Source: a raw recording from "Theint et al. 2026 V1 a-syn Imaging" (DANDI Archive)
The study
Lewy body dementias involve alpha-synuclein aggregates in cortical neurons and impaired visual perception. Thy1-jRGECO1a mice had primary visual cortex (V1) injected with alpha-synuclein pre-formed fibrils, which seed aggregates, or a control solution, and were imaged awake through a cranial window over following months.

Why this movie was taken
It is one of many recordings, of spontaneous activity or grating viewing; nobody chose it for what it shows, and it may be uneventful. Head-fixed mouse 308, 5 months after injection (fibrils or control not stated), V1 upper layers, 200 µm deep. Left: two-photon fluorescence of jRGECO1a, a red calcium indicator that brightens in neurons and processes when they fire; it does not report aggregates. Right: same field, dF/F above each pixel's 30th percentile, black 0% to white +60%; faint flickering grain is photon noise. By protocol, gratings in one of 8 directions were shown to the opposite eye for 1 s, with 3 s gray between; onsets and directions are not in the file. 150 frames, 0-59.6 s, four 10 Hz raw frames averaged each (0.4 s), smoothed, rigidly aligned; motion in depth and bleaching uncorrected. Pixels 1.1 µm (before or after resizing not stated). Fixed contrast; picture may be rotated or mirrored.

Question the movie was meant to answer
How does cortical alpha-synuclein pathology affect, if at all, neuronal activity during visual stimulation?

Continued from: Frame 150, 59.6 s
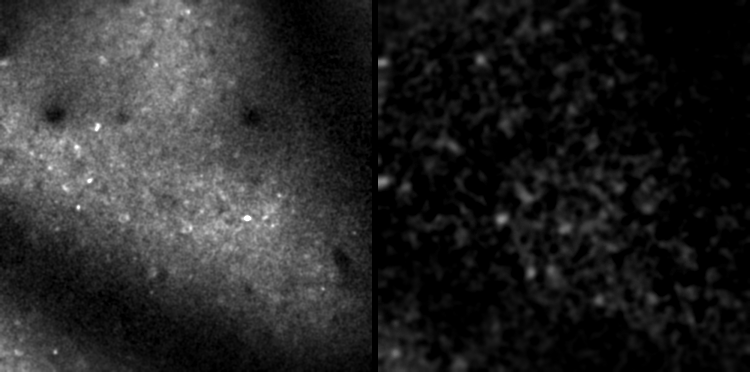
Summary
Superficial V1 neurons integrate thalamic and local input. Their spikes admit calcium, which jRGECO1a reports as brief somatic brightening. Activity here was sparse and staggered, but it kept time with the 4 s stimulus cycle. Diffuse brightening recurred in all 15 cycles, near 1.6, 5.6, 9.2, 13.6 s and so on to 57.6 s. Somatic transients began least often during it and about three times more often 1.2-2 s later. Several neurons repeated at their own phase: the cell beside the brightest punctum and a frequent partner to its left (both at 2.8, 6.8, 18.8, 23.6 and 34.8 s), a central cell (13.2, 33.2, 41.2, 53.2 s) and one between the penetrating vessels (6.8, 18.8, 30.8, 50.8 s). The neuron near the lower vessel shadow was the strongest repeat participant (3.6, 12.4, 20, 24.4, 27.6, 30.4, 39.6, 45.2 s).

The diffuse rises were proportionally largest in the dim vessel shadow and came without loss of sharpness, so they are probably largely stray screen light or out-of-focus fluorescence, with neuropil input possible. Clear depth shifts were confined to 44.8-45.6 and 54.0-55.2 s, with milder ones near 43 and 52 s.

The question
This movie does not answer it. Treatment is not stated, only one animal and time point are shown, and jRGECO1a does not report aggregates. It does show that, five months after injection, some neurons in this field still produce strong calcium transients, and that their timing follows the 4 s period of the gratings. A spontaneous recording of the same mouse at the same age lacked that period, in both field brightness and somatic onsets, so visual drive is likely. Exact onsets and directions remain unknown, so tuning and response strength cannot be measured. Sparseness cannot be called a deficit: superficial V1 is often sparsely active in healthy mice, and dips (22.4-23.2, 58.4 s) or defocus (54.4 s) can hide activity. An answer needs fibril and control cohorts, onset-aligned responses and motion-corrected cell traces.

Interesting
1. Neurons preferred different points of the 4 s cycle: the central cell peaked with the onset of the diffuse rise, others 1.2-2 s later. Grating-on, grating-off and delayed responses could explain this. High confidence in the locking, low in which is which. The stimulus log would settle it.

2. After 45.2 s the strong neuron near the shadow gave at most a faint signal, near 53 s, while a close neighbour responded at 47.6-49.2 s. Neighbours with different tuning, adaptation or a changed plane could explain this. Separate cells are fairly likely; a true change in drive is uncertain. Repeated trials with volumetric imaging would distinguish these.

3. Field brightness often dipped about a second after each diffuse rise, deepest at 22.4-23.2 and 58.4 s, while puncta stayed sharp. Blood absorption may contribute, since gratings lower even a calcium-insensitive signal in V1 (PMC12119086), but screen light or neuropil quieting could too. Moderate confidence that it is mostly non-neuronal. A calcium-insensitive reference and a recording with the laser off would test this.

